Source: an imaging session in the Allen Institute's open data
# A motor cortex neuron that won its task for two and a half minutes

One neuron in a mouse's motor cortex was put in charge of a water spout. For 13 trials it earned nothing. Then came a first drink, and 30 seconds later the cell was at its most active of the session. It won 15 rewards in 16 trials. It also began to burst just after each reward, as the mouse broke off its licking. The mouse licked less and less, then stopped collecting water. When full drinks resumed, the neuron was back near its pre-task level and that burst was gone.

Most of its neighbours were steadier. Their responses to drinking lasted the whole session, and so did much of their pattern of joint activity. The session shows a fairly stable local circuit in which one cell was briefly driven very hard. It gives no evidence that a lasting skill was acquired.

## The circuit and the experiment

The cells lay 125 µm deep in primary motor cortex, at the top of layer 2/3, in a three-month-old female mouse. Neurons in this layer combine local input with sensory and thalamic input, and excite the deeper cells that send commands out of cortex. The mouse expressed the red calcium indicator jRGECO1a under the Thy1 promoter (Dana et al., 2018, PLoS One), so the cells are probably mostly pyramidal neurons. It had also been injected to label noradrenaline axons, but none of the signals here can be assigned to those axons.

Fifteen hand-picked cells were followed at about 19 frames per second, for two usable minutes of rest and then 17 minutes of task. Rest means only that no task was running. Activity is given as ΔF/F, the percentage rise in fluorescence above a cell's baseline, including any light from surrounding tissue. Changes in it are given in percentage points. A burst is a transient that peaks above 50%.

Each trial began with a tone. Whenever one chosen cell, the conditioned neuron, exceeded a fixed brightness, the spout stepped toward the mouth, faster the brighter the cell. It had to travel 6 mm within 10 seconds, and the mouse then had 10 seconds to lick for water. After a reward, the next trial waited until the neuron had been quiet for 0.2 seconds. The loop worked as designed: across trials, the spout's step signals tracked this neuron's time above threshold with a correlation of 0.98. The spout arrived on 36 of 86 completed trials, and the mouse drank on 29.

In other mice on this task, the conditioned neuron typically about doubles its activity over 40 trials while most surrounding cells change little (Daie et al., 2026, bioRxiv preprint). Everything below comes from one session in one mouse unless another source is named. The four periods used to describe it were drawn after seeing the behaviour.

## The neuron surged within half a minute of the first drink

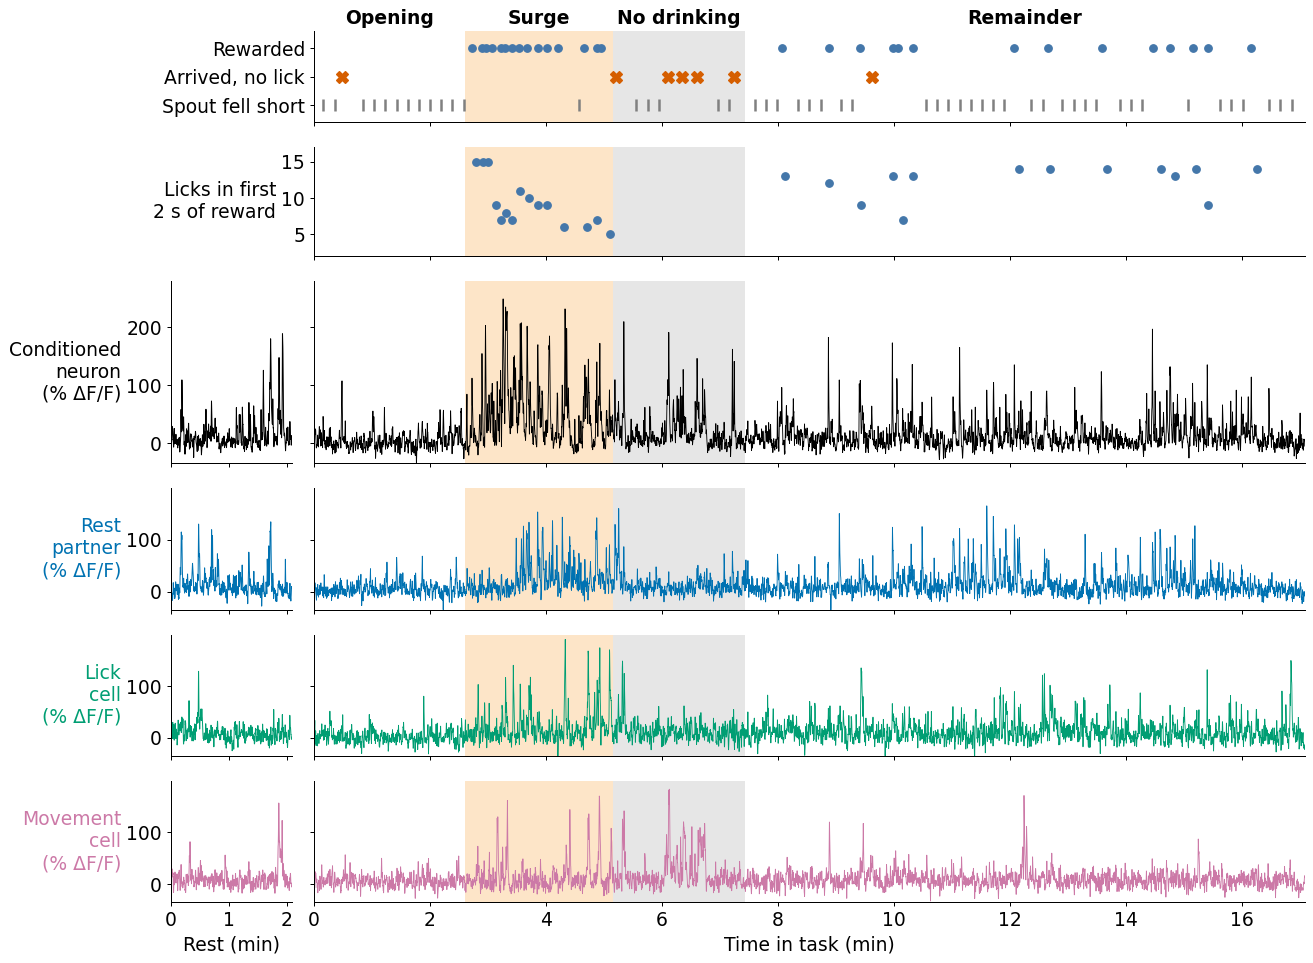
The figure shows trial outcomes, licking, the conditioned neuron and three neighbours, which are named for properties described below. In the opening 13 trials the conditioned neuron averaged 4% ΔF/F and produced 3 bursts per minute. The spout arrived once, and the mouse did not lick it.

In the next 16 trials, the surge, the neuron averaged 47% and produced 21 bursts per minute. The median burst grew from 66% to 114%. The cell's most active ten seconds, averaging 123%, were centred just 30 seconds after the first reward. The spout now arrived in a median of 2.7 seconds.

The rise was selective. The conditioned neuron gained 43 points, two neighbours gained 19 each, and the other twelve stayed within 8 points of where they had been. A general brightening of the tissue cannot produce that pattern.

Brain motion, the only available sign of body movement apart from licking, nearly doubled during the surge. It does not account for the rise: at moments when the brain was still, the neuron averaged 34%, against 3% at still moments in the opening. The focus also shifted by about 1.4 µm near the start of the surge. But a similar shift later in the session changed the cell's activity only from 12% to 15%, and the cell fell to baseline for one whole trial late in the surge.

The speed and selectivity suggest that reward quickly raised an input which this cell receives more strongly than most of its neighbours. The mouse may have been repeating whatever it had just done. Arousal on finding water could have had the same effect, and no rewards were given independently of the neuron to tell these apart.

## A second burst came when the mouse cut its drinks short

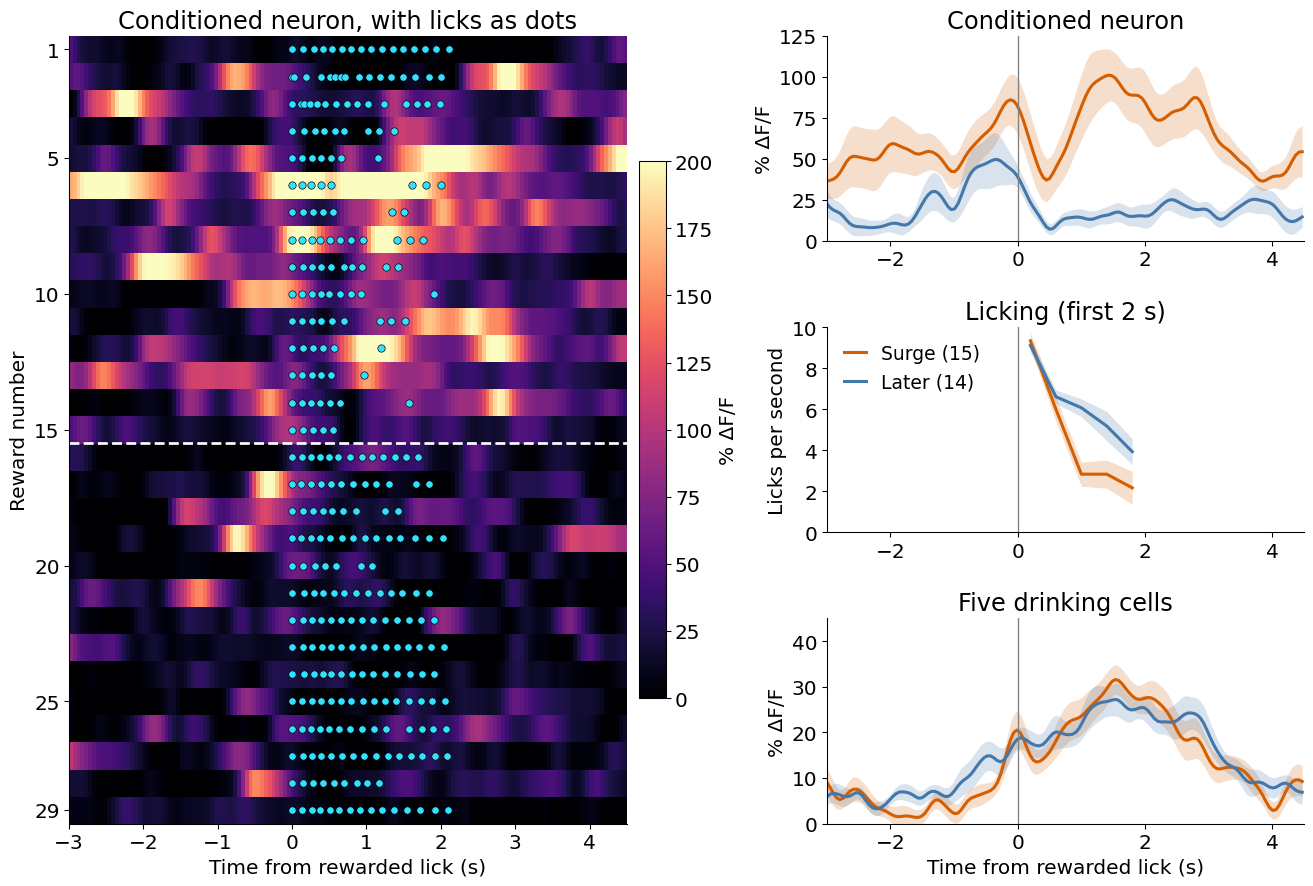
The left panel shows the conditioned neuron around each of the 29 rewards, with the surge above the dashed line and dots for licks in the first two seconds. The other panels show averages with their standard errors.

A neuron that had learned the trial's structure might fire at the tone and stop when the spout arrived. This one did neither. Its response to the start of a trial was −2 ± 3 points. In the surge, 77% of its above-threshold signal came after arrival or between trials. The task's rules alone produce that share, because a burst ends the approach and continued firing delays the next trial. The same activity, shifted in time and run through those rules, also gives 77%.

The timing around reward is more telling. The activity had two peaks of similar size. The first, 86%, came just before the lick. The signal then fell to 37% half a second into drinking, and climbed again to 103% at 1.4 seconds. A decaying calcium signal cannot climb, so the cell was being driven anew.

From one to three seconds after surge rewards, the neuron was 50 points above its level a few seconds before the lick (p < 0.001 against shifted reward times). This firing held up the next trial after 10 of 15 rewards, a delay also seen in other mice (Daie et al., 2026). For the 14 later rewards the same measure was −4 points (early against late, p = 0.002). Five neighbours that respond during drinking showed no such loss as a group: they averaged 18 points in the surge and 20 afterwards.

The burst came as licking broke off. On the last 12 surge rewards, steady licking stopped after a median of only 0.7 seconds, and the neuron averaged 113% between one and two seconds. On the first three rewards the mouse licked for longer, and the neuron averaged 20%. Later bouts lasted about 1.9 seconds, and it averaged 15%. Stopping early was not enough by itself, since two short late bouts drew only 28%.

Motor cortex pyramidal cells are known to respond to novel reward and to habituate over days (Lee et al., 2022, eLife). This burst fits that picture poorly, because it was absent at the very first reward and came and went with a change in how the mouse drank. More likely it reflects an input tied to some movement that interrupted licking, or one that steady licking suppresses.

## The mouse stopped drinking while the neuron still delivered

The first three rewards each drew 15 lick contacts in two seconds. The last four of the surge drew only 5 to 7. Over the next ten trials the neuron brought the spout into reach five times, and the mouse collected none of those rewards. Three minutes passed without a drink. Afterwards licking recovered to a median of 13 contacts per reward.

The neuron did not fade simply because rewards stopped. It had already fallen from 93% over its best four trials to 41% over the last three of the surge, and all seven were rewarded. Across the session, the weaker the licking, the larger the neuron's activity after reward (rank correlation −0.61). Within the early or the late rewards alone, that relation was about −0.4 and not significant.

Mice are known to move between engaged and disengaged states lasting minutes (Hulsey et al., 2024, Cell Reports). This pause was not a still one, however. The brain moved at least as much as in the surge, and for about 75 seconds it sat roughly 1 µm to one side, as if the mouse had changed posture. One guess is that the action which drove the neuron competed with drinking. Brief satiety after 15 rewards in 138 seconds is another, and a changed posture could also have made the tongue miss the spout. In any case, the reward count understates what the neuron did in these trials.

## Late performance was no better than rest

In the remaining 47 trials the spout arrived 15 times, or 32%, taking a median of 7.2 seconds. Compared with the opening this looks like retained learning. Compared with rest it does not. Before the task began, the neuron averaged 16% ΔF/F and 10 bursts per minute. In the remainder it averaged 13% and 8 bursts per minute. The opening trials were the unusually quiet period, and the one in which the brain moved least.

A simple rule that sums above-threshold fluorescence predicts about 95% of held-out trial outcomes. By that rule, resting activity would have delivered the spout in about half of all ten-second stretches. Nor did a late reward help the next trial: the spout arrived on 5 of 14 trials that followed a reward, and on 10 of 32 that did not.

The task also became harder without anyone changing it. The neuron's baseline dimmed by 14%, about as much as its neighbours' did, probably through bleaching. The fixed threshold therefore rose from 54% to 79% above baseline. Without dimming, the rule predicts 23 late arrivals instead of 15. With the same dimming applied to rest, it predicts success on about a third of trials, which is what the mouse achieved.

Dimming thus cost some rewards, but it cannot explain the end of the surge, which was over within a few minutes. Spontaneous bursting could explain the late successes. The comparison is rough, because the rest period was short and uneven: its first half predicts success on 17% of trials and its second on 51%.

## Neighbours marked the stages of a drink

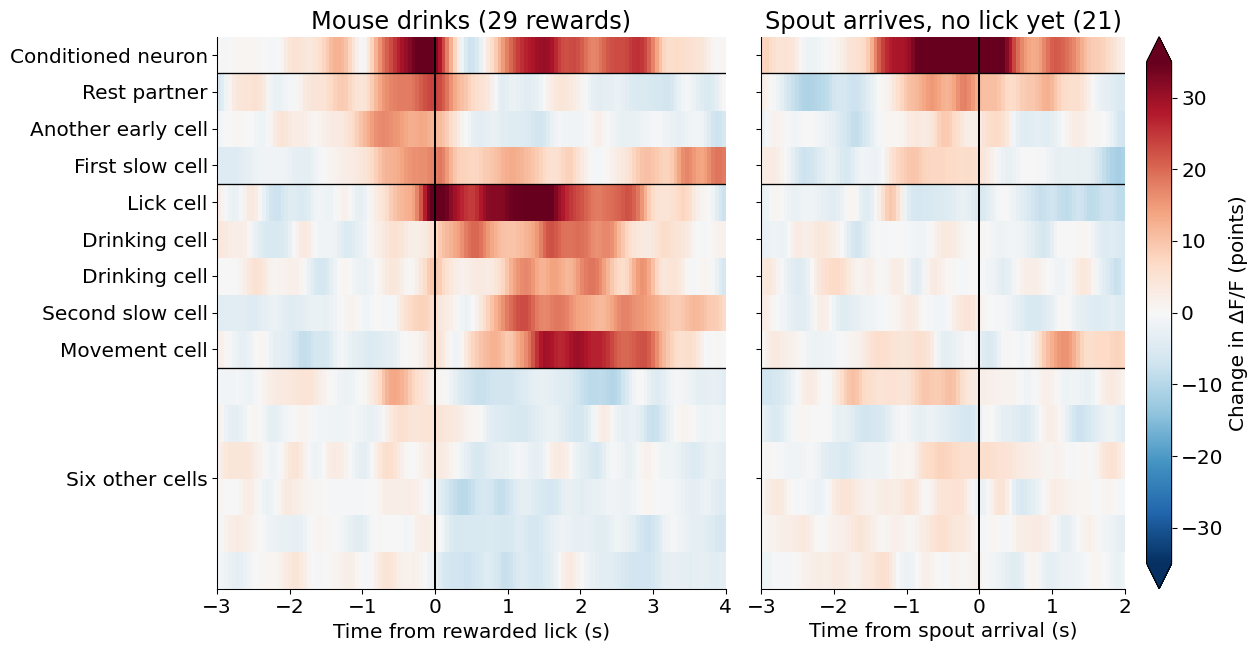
Each row is one cell, shown around the rewarded lick on the left and around spout arrivals with no lick for at least two seconds on the right. Eight of the 14 neighbours were reliably excited around rewards, and they fell into an early and a late group.

Three early cells rose by 12 to 17 points in the second before the lick. Two of them rose less than half as much when the mouse licked late as when it licked promptly, so they may partly accompany the conditioned neuron's burst. Five drinking cells followed. One, the lick cell, peaked at about the first tongue contact and stayed active afterwards, more so when licking was brief. The other four peaked between 1.2 and 2.2 seconds after contact. From one to three seconds after reward, these five were 14 to 26 points above their earlier level.

This mouse's hesitancy provides a useful test. In the second second after a rewarded lick, the drinking cells rose by 21 points on average. At the same delay after an arrival without licking, they changed by −1 point (p < 0.001). As a group they therefore follow the act or the consequences of drinking, and not the spout's approach. Tongue movement, swallowing and taste cannot be separated here. One of them, the movement cell, needed no water: it was most active in the period without drinking.

These preferences were fairly stable. Across the 14 neighbours, responses to surge rewards and to later rewards correlated at 0.76. All four cells that responded significantly to the early rewards did so again to the later ones, and the fifth grew from 6 to 22 points. Three quiet cells dimmed by 6 to 8 points as drinking began. That could be inhibition, but it is small enough to be tissue movement or a fall in background fluorescence.

The staggered timing may reflect different cells receiving input about successive parts of the act, from reaching with the tongue to swallowing and settling.

## The circuit kept much of its resting structure, but the neuron changed partners

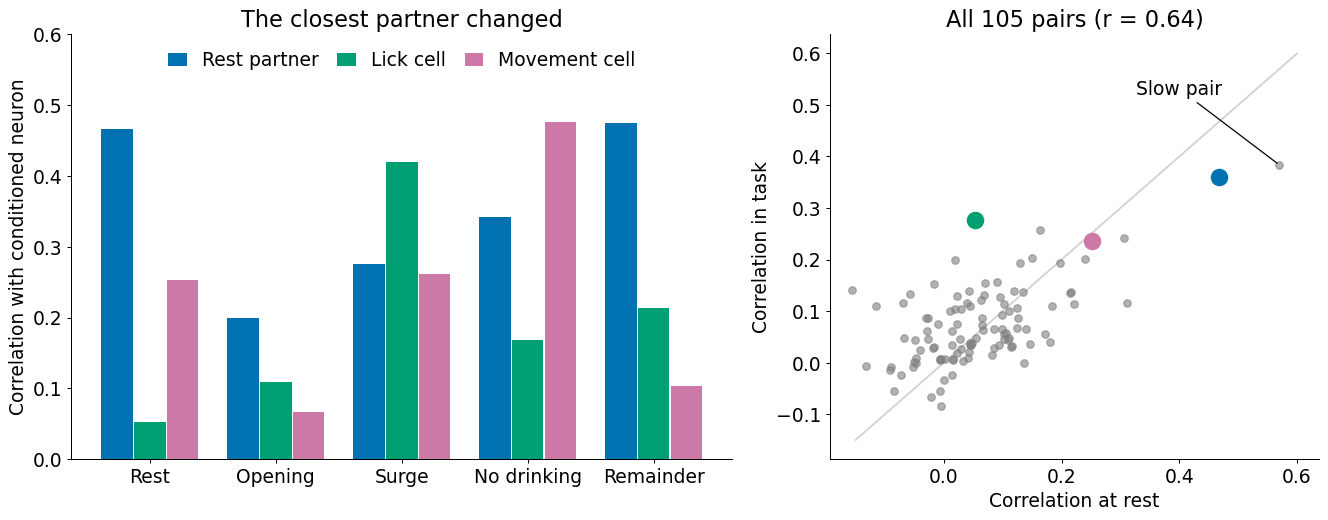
Most pairs of cells were only weakly correlated, averaging 0.06 at rest and 0.08 in the task. Even so, the pairs that fluctuated together at rest tended to do so in the task (right panel; r = 0.64 across 105 pairs, p < 0.001, or 0.50 without the two strongest pairs). Removing the background signal shared with the quietest cells did not weaken this. Much of the task's joint activity thus probably followed connections or shared inputs that were already there.

Within that structure, the conditioned neuron's closest companion changed (left panel). At rest it was the cell called the rest partner, with a correlation of 0.47. During the surge it was the lick cell, at 0.42, up from 0.05 at rest. That lead came from the seconds around rewards: away from them the lick cell fell to 0.19, below the rest partner. While the mouse was not drinking the closest was the movement cell, at 0.48. In the remainder the rest partner led again at 0.47, and the movement cell fell to 0.10. Chance correlations in the shorter periods reach about 0.2.

The movement cell is named for the fact that 67% of its large bursts fell near a shift of the brain, against 38% expected by chance and 32% for the rest partner. These two partners were essentially uncorrelated with each other (0.02), although each fired with the conditioned neuron.

Most striking, the rest partner missed the start of the surge. For the first 40 seconds after the first reward it averaged 6% while the conditioned neuron averaged 62%. It then switched on abruptly and averaged 35% for nearly two minutes. The surge therefore did not begin as an amplification of the pair's usual joint bursts.

A plausible reading is that the conditioned neuron belongs to several overlapping groups of cells, each with its own input, so that the mouse had more than one way to move the spout. Such changes in correlation need no rewiring. A change in which input is active would be enough.

## Two slow cells followed the body

Two neighbours stood apart. Their signals wandered continuously, with fluctuations lasting about a second, instead of forming isolated bursts. They were the most strongly correlated pair both at rest (0.57) and in the task (0.38). They shared almost no frame-to-frame noise, so they are not one cell counted twice.

They also tracked brain motion more closely than any other cells, with correlations of 0.36 and 0.25 where chance reaches about 0.1. The first slow cell rose before licks, even when those came long after the spout's arrival. It also rose by a modest 6 points at the start of a trial, as did the lick cell, by 9 points, on trials that did not follow a drink. The second slow cell rose during drinking. Neither slow cell gained more than 4 points in the surge.

They may be steadily firing cells that report movement or arousal. If so, their small change is further evidence that the surge was more specific than general excitement. But this is a guess, and movement of the tissue may contribute to their signals: two of the quiet cells dimmed with motion, at correlations of −0.16 and −0.20.

## What the session adds

In this patch of upper layer 2/3, responses to drinking and the broad pattern of correlations held for the whole recording. Against that background, one neuron could triple its resting activity within moments of the first rewards, burst as the mouse cut its drinks short, and give up both within minutes. A large, selective rise in a conditioned neuron is therefore not enough to show that something lasting has been learned. Here it is most simply explained by a passing state or action of the animal, though a short-lived synaptic change cannot be excluded.

